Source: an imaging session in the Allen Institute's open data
# When slow waves subside, deeper inhibitory cells in visual cortex switch on

For two minutes, the inhibitory neurons in one column of a mouse's visual cortex rose and fell together in large, irregular waves. Then, within about half a second, a group of cells a quarter of a millimetre down switched on and stayed on. The waves subsided, and a second group, lying mostly near the surface, faded. Two minutes later the deep cells dropped, the waves came back, and the shallow cells came back with them.

These two groups are partners on one timescale and opposites on another. Both rise on each wave, yet over several seconds one is high when the other is low. A third pattern appeared once, in a surge centred on the depths between them. Which inhibitory cells are active therefore depends on the state of the network, in a way that an average over all of them would hide.

The evidence is six minutes of activity in one mouse. Those minutes could not be matched to the record of what the animal saw and did, so the states described here are defined by the neurons alone.

## The circuit and the experiment

Cortical inhibition comes from several families of cells. Parvalbumin cells act quickly on the cell bodies of excitatory neurons. Somatostatin cells inhibit dendrites, and many send axons up to layer 1. VIP cells, common in upper layer 2/3, mainly inhibit other inhibitory cells. Layer 1 has its own residents, including neurogliaform cells, which produce slow, lasting inhibition. All of them work within a cortex that moves between a synchronized state, typical of drowsiness and quiet rest, and a desynchronized state, typical of alertness.

In this four-month-old male mouse, the calcium indicator jGCaMP8s was expressed across inhibitory neurons, without distinguishing the families. A two-photon microscope imaged eight planes of primary visual cortex, each 400 µm wide, from 36 to 310 µm deep, nearly 11 times per second. "Deep" here therefore means roughly lower layer 2/3. The planes held 489 distinct cell bodies. The numbers below refer to the 349 whose signal exceeded their measurement noise. Activity is given as the fractional change in fluorescence (ΔF/F), or in standard deviations (SD) of a cell's own fluctuations. The neuropil, the mesh of inhibitory axons and dendrites between cell bodies, gives a pooled measure of the local network.

The session belonged to the earliest stage of training on a change-detection task. A grating changed orientation 122 times, about every 7 s, and free water followed each change. The mouse licked 2.7 times per second before a change and 5.2 times per second after it, and it hardly ran.

The neural record, however, covers 355 s at the stated imaging rate, while the session's clock covers 940 s. No placement of the shorter record within the longer one revealed responses to the grating changes beyond chance. An artificial response of 0.1 ΔF/F added to a fifth of the cells was enough to find the correct placement. The activity may come from a separate stretch of imaging, perhaps during set-up. It cannot tell us how these cells respond to gratings, reward or running, or what they do before a lick.

## The whole column changes state together

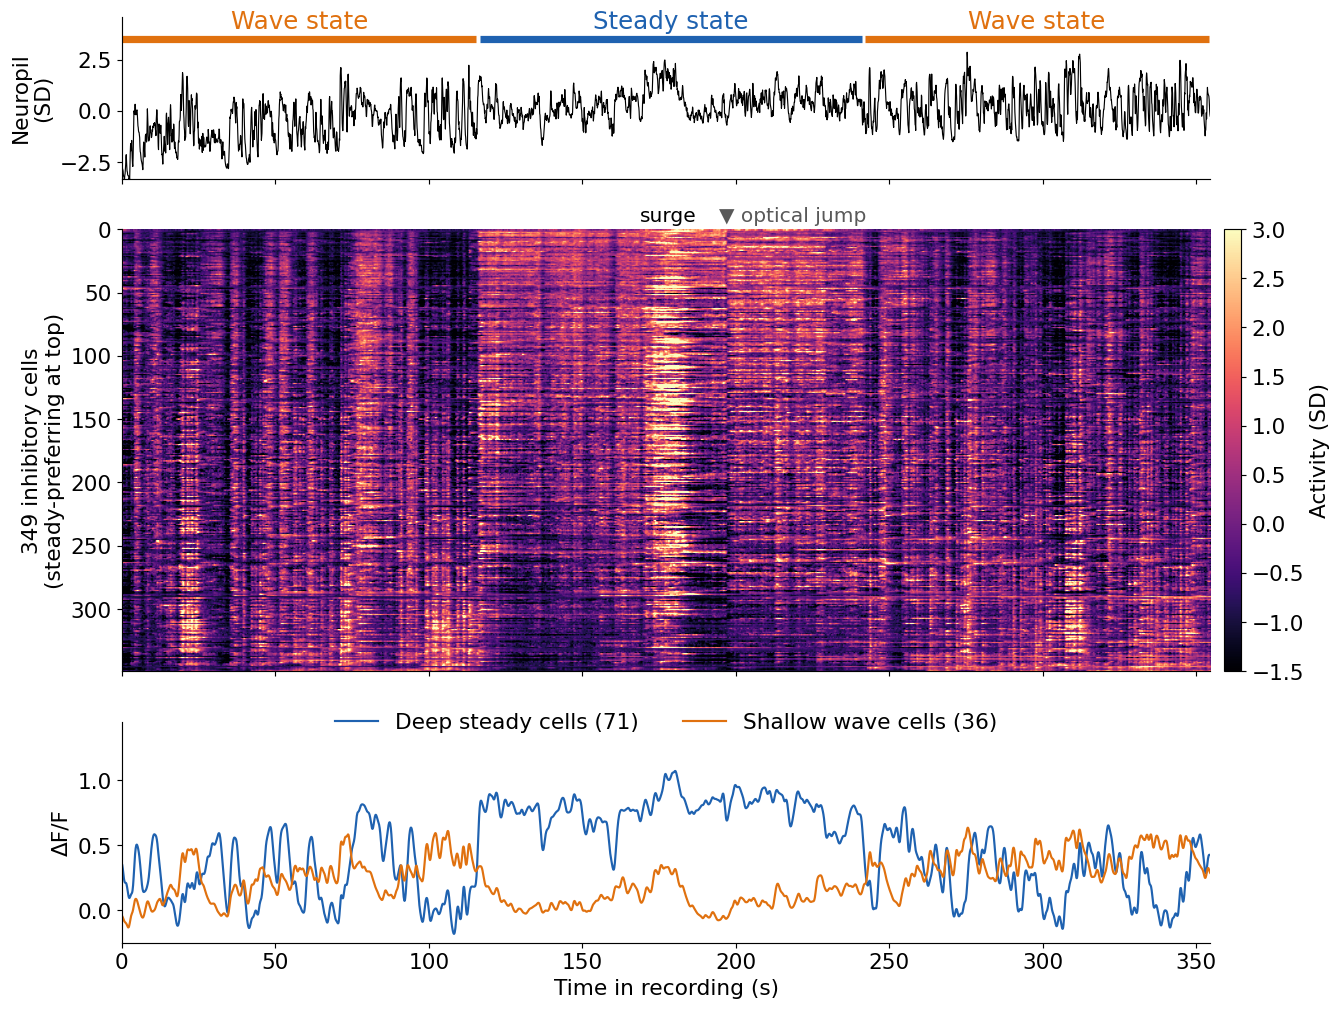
The recording falls into three parts. In the first and last, here called the wave state, the neuropil produced 90 large waves in 227 s. A wave lasted about 0.7 s at half its height. The median interval was 2.1 s, but the middle half of intervals ranged from 1.5 to 3.0 s, so the waves kept no fixed rhythm. They came in trains, broken by calmer spells of several seconds.

Between about 116 and 241 s the column held a steady state. Its fluctuations at 0.3–1.5 Hz shrank to 45% of their former amplitude, and the average correlation between two cells in that band fell from 0.33 to 0.13. The inhibitory population did not go quiet: its mean activity rose from 0.21 to 0.32 ΔF/F.

Waves spanned the imaged depth. The neuropil at 36 µm and at 270 µm followed almost the same course (correlation 0.96). They also spanned its width, since cells less than 50 µm apart were barely more correlated than cells more than 300 µm apart (0.36 against 0.33).

This looks like the familiar alternation between synchronized and desynchronized cortex. The probable source of the waves is shared excitation that swells and collapses across the local network. A rise in arousal is the likeliest reason they subsided. In other work, cholinergic and noradrenergic axons in cortex track arousal even in mice that are sitting still (Reimer et al., 2016, Nature Communications). Here that remains an inference, and a change on the screen could also have started the steady state.

## A third of the cells switch on, and a sixth are suppressed

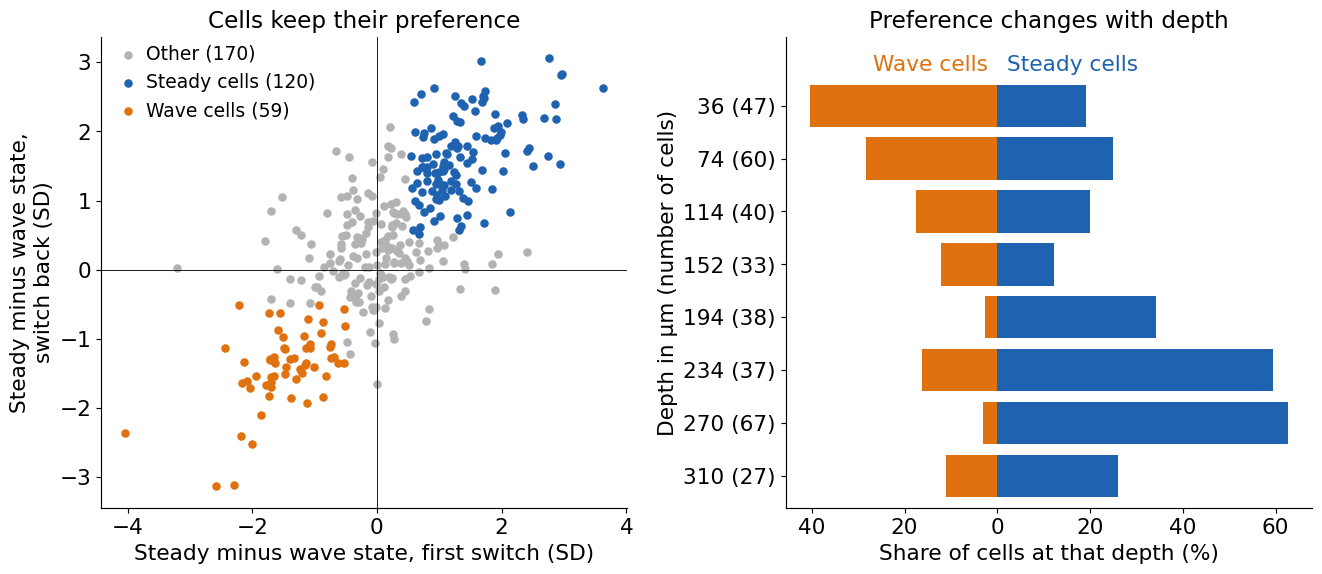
Of the 349 cells, 120 (34%) were more active in the steady state, by at least half an SD, both when it began and when it ended. These are the steady cells. Another 59 (17%), the wave cells, were suppressed in the steady state by the same standard. Only eight cells changed by that much in contradictory directions at the two switches. Preferences formed a continuum, so the two names describe its ends.

One long episode is thin evidence. Preferences at the two switches correlated at 0.78, but slow activity cut at arbitrary times occasionally agreed as well. Stronger support comes from the many brief changes inside the wave state, as trains of waves strengthened and died away. Activity fell with wave strength in 170 cells and rose with it in 68, where chance would give about nine of each and seldom more than 40. Each cell's relation to wave strength in the first two minutes predicted its relation in the last two with a correlation of 0.89, higher than in any of 1,000 time-shifted comparisons.

The brief changes also sorted cells in the same way as the long episode. Of the 120 steady cells, 115 tended to fall as waves strengthened, and 50 of the 59 wave cells tended to rise. State preference thus behaves like a property of the cell, at least over minutes.

A likely basis is that different cells carry different receptors for the same modulatory signal. In mouse visual cortex, an inhibitory subtype's state preference follows its gene expression, including that of its acetylcholine receptors, and opposite preferences occur within a single family (Bugeon et al., 2022, Nature).

## Depth predicts a cell's preference, but its neighbour does not

In the two shallowest planes, at 36 and 74 µm, roughly layer 1 and its lower border, 34% of cells were wave cells and 22% were steady cells. In the three deepest planes, at 234–310 µm, only 8% were wave cells and 54% were steady cells. Wave cells were commonest at 36 µm, where they made up 19 of 47 cells. Steady cells were concentrated at 234 and 270 µm, where they made up 64 of 104.

The changes were large. The 71 deep steady cells rose on average from 0.27 ΔF/F in the wave state to 0.75 in the steady state. The 36 shallow wave cells fell from 0.34 to 0.09. Averaged over all their cells, the deep planes doubled their signal (0.22 to 0.49), while gains and losses in the shallow planes nearly cancelled (0.22 to 0.19).

The arrangement is not a simple gradient. At 310 µm the share of steady cells dropped back to 26%, although that plane was dim and the least stable. Both kinds of cell also occurred at every depth. Within a plane, a cell was no more like its nearest neighbour, typically 31 µm away, than like any other cell.

Intermingled cell types whose proportions change with depth would produce this pattern. A reasonable guess is that many deep steady cells are somatostatin cells and many shallow wave cells are neurogliaform cells. Bugeon and colleagues found an arousal-preferring somatostatin subtype, and a neurogliaform-type population most active in the synchronized state. But they also found parvalbumin subtypes of both preferences, and no cell here has a molecular identity. The suppression near the surface is notable because layer 1 cells as a group are known to be excited by cholinergic input (Alitto and Dan, 2013, Frontiers in Systems Neuroscience). Here, at 36 µm, suppressed cells outnumbered activated ones two to one.

## The two groups rise together on each wave

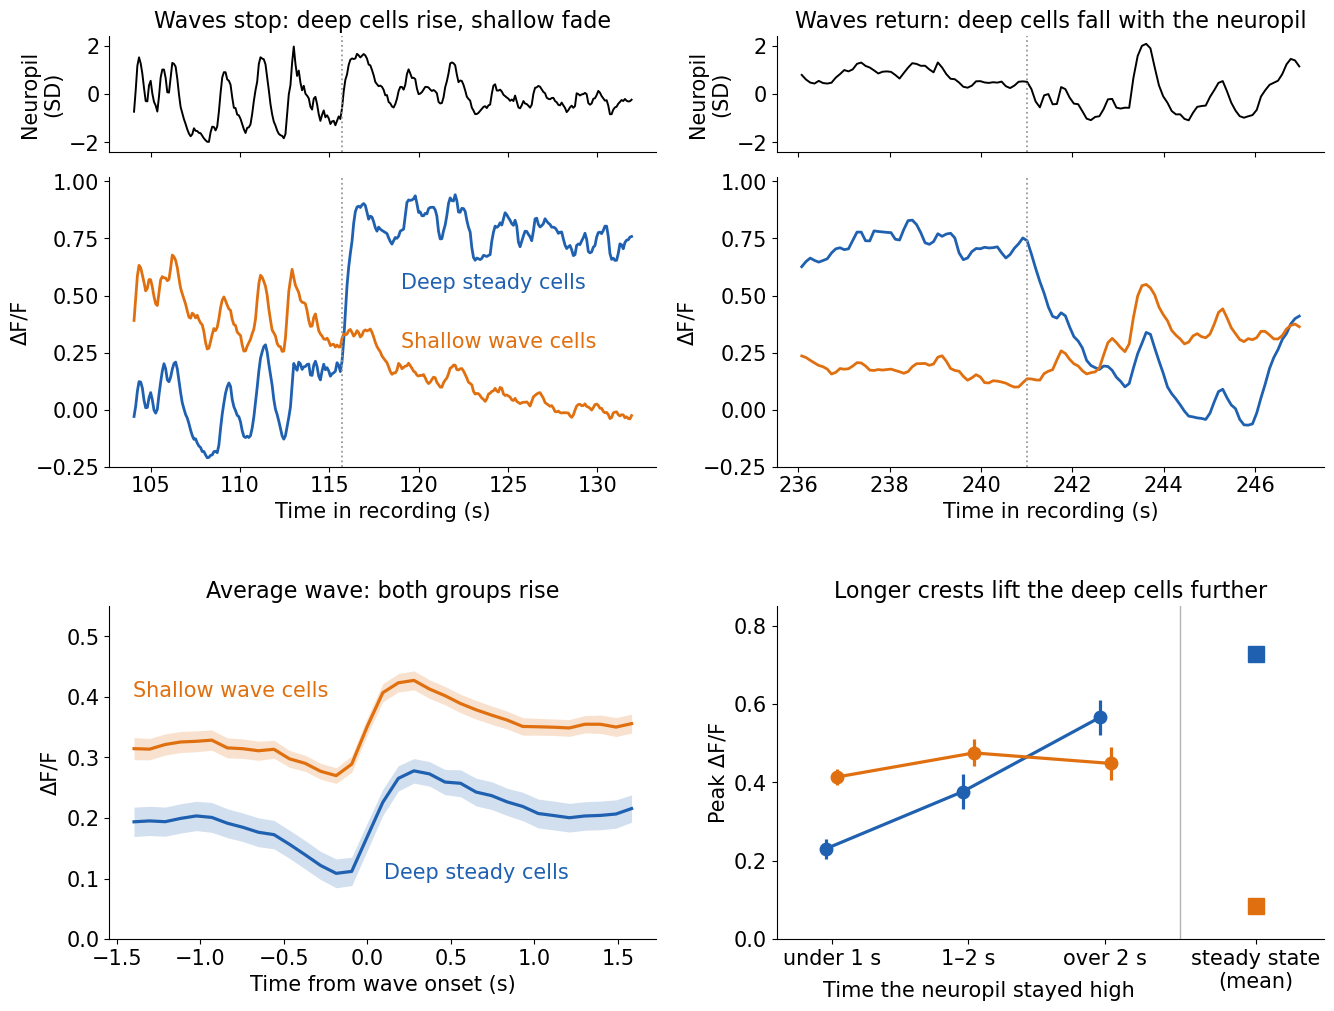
If the two groups simply silenced each other, a wave that lifted one should lower the other. That did not happen. Across 87 waves, 334 of the 349 cells rose reliably and none reliably fell. Even with the entire surrounding neuropil signal removed, 273 still rose. Deep steady cells and shallow wave cells gained the same amount on an average wave, 0.14 ΔF/F.

The sign of their relationship depended on the timescale. At the speed of single waves, the two groups correlated at +0.78 in the first wave period and +0.77 in the second. Over several seconds, in those same periods, they correlated at −0.41 and −0.51. With fast and slow changes mixed, the correlations were only −0.03 and −0.12, and the groups would have seemed unrelated.

For the deep cells, the length of a crest mattered. They peaked at 0.23 ΔF/F when the neuropil stayed high for under a second, and at 0.57 on the 17 occasions when it stayed high for over two. In a calm spell near 80 s they held 0.72, about their steady level. The shallow cells peaked at similar levels on short and long crests (0.41 and 0.45).

A fast, common excitation probably reaches nearly every inhibitory cell with each wave. A slower influence may then set each cell's background level, raising some and lowering others. Alternatively, the deep cells may simply build up whenever activity is sustained. Somatostatin cells receive synapses that strengthen with repeated use, and the indicator itself accumulates during sustained firing.

## The deep cells switch with the network, and the shallow cells trail

When the steady state began, the deep steady cells completed most of their rise, from 10% to 90%, in about 0.6 s. The neuropil rose with them, reaching its halfway point about 0.1 s earlier. The shallow wave cells faded much more slowly, with a time constant of about 5 s. When the state ended, the deep cells and the neuropil started falling together at 241 s, about 2.5 s before the first large wave peaked.

The shallow cells also trailed during the shorter trains of waves. In both wave periods they were highest about 1.5 s after wave strength peaked. The deep cells were lowest about half a second before the peak, a lead too small to be sure of. Slow clearance of calcium could account for some or all of the shallow cells' delay.

It is tempting to see the deep cells as a brake, and other work offers the parts for one. Parvalbumin and somatostatin cells control transitions between active and silent cortical states (Zucca et al., 2017, eLife). In auditory cortex, somatostatin cells strongly inhibit the layer 1 cells marked by the gene Ndnf (Abs et al., 2018, Neuron). One deep population could therefore both damp the waves and suppress the shallow cells.

This recording gives that idea little support. The lower the deep cells were just before a wave, the further the wave rose (correlation −0.47). Much of this reflected a lower starting point, because the link to the height of the crest was weak (−0.11, or −0.25 allowing for slow drift). Among waves of equal size, higher deep activity beforehand did not weaken the shallow cells' response. And at 160 s the deep cells briefly fell to their wave-state level without releasing a train of waves. They may simply follow the same signal as the rest of the network, and the shallow cells may fade because they lose the drive of the waves.

## A single surge cuts across both groups

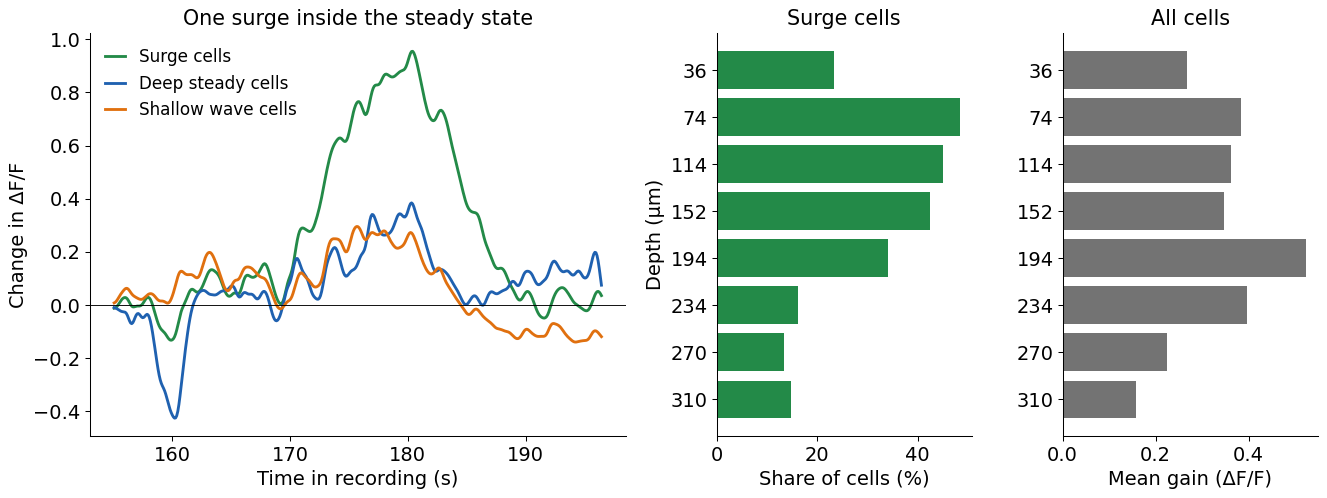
About a minute into the steady state came the largest event of the recording. It began near 170 s, peaked at 180 s and stayed above half its height for 11 s, without any return of the waves. Two-thirds of cells rose by more than half an SD. Suppression was rare: 14 cells fell by that much, and only four by more than one SD.

The 108 surge cells (31%) rose by more than 2 SD, gaining on average 0.77 ΔF/F. They made up 47% of the cells at 74–152 µm but only 15% of those at 234–310 µm. The contrast was milder in ΔF/F: the average cell gained 0.37 and 0.26 at those depths, and most, 0.52, at 194 µm.

The surge was not a stronger version of the steady state. A cell's response to it was unrelated to its state preference (correlation 0.04), and the surge cells included 36 steady cells and 10 wave cells. The deep steady cells gained a modest 0.25 ΔF/F. The shallow wave cells, which the steady state had suppressed, reversed and gained 0.22, then sank below their earlier level once the surge had passed.

Although the surge happened only once, its cells had shown themselves before. Cells that responded strongly to it also tended to rise briefly in the first seconds of the steady state, and during the calm spell near 80 s (rank correlations 0.45 and 0.43). They seem to mark episodes of activation, whereas the deep cells hold their level for minutes.

Their depth suggests VIP cells, as does, weakly, their slightly smaller size (13.0 against 14.4 µm across). In anaesthetized mice, strong stimulation of the cholinergic basal forebrain preferentially recruits VIP and layer 1 cells through nicotinic receptors (Alitto and Dan, 2013). The surge may have been a natural counterpart, such as a startle or a bout of movement. One observation sits uneasily with the standard circuit. If the surge cells were VIP cells and the deep cells were their somatostatin targets, the deep cells should have dropped, yet only 7 of the 71 did so by half an SD. Either other excitation outweighed that inhibition, or one of the guessed identities is wrong.

## What else could explain this

Light from the neuropil cannot explain the opposing groups. It behaved like a steady cell around nine in ten deep cells, and like a wave cell around only three cells in the column. Yet with all of it subtracted, 119 steady cells and 59 wave cells remained. Twelve probable double sightings of a cell in two planes were counted once. Including the noisy cells left the picture similar, with 32% steady cells and 15% wave cells. Gradual drift cannot produce a change that reverses when the waves return.

The optics did shift. At 197 s many cells abruptly became brighter or dimmer, probably through a small change of focus, and the deepest plane jumped several more times. The comparisons between states each stay on one side of the main jump. That jump also revealed which cells were sensitive to focus. This sensitivity was weakly related to state preference overall (rank correlation −0.10) but more strongly within some planes (−0.5 to +0.4), so movement may colour individual cells' preferences. The depth pattern persisted in the least sensitive half of the cells.

Arousal, movement and visual input remain unseparated, and any of them could have driven the changes of state. Whatever the trigger, the inhibitory cells of this column did not answer as one. They shared each wave, but different mixtures of cells, concentrated at different depths, were most active during wave trains, during the steady state and during the surge.

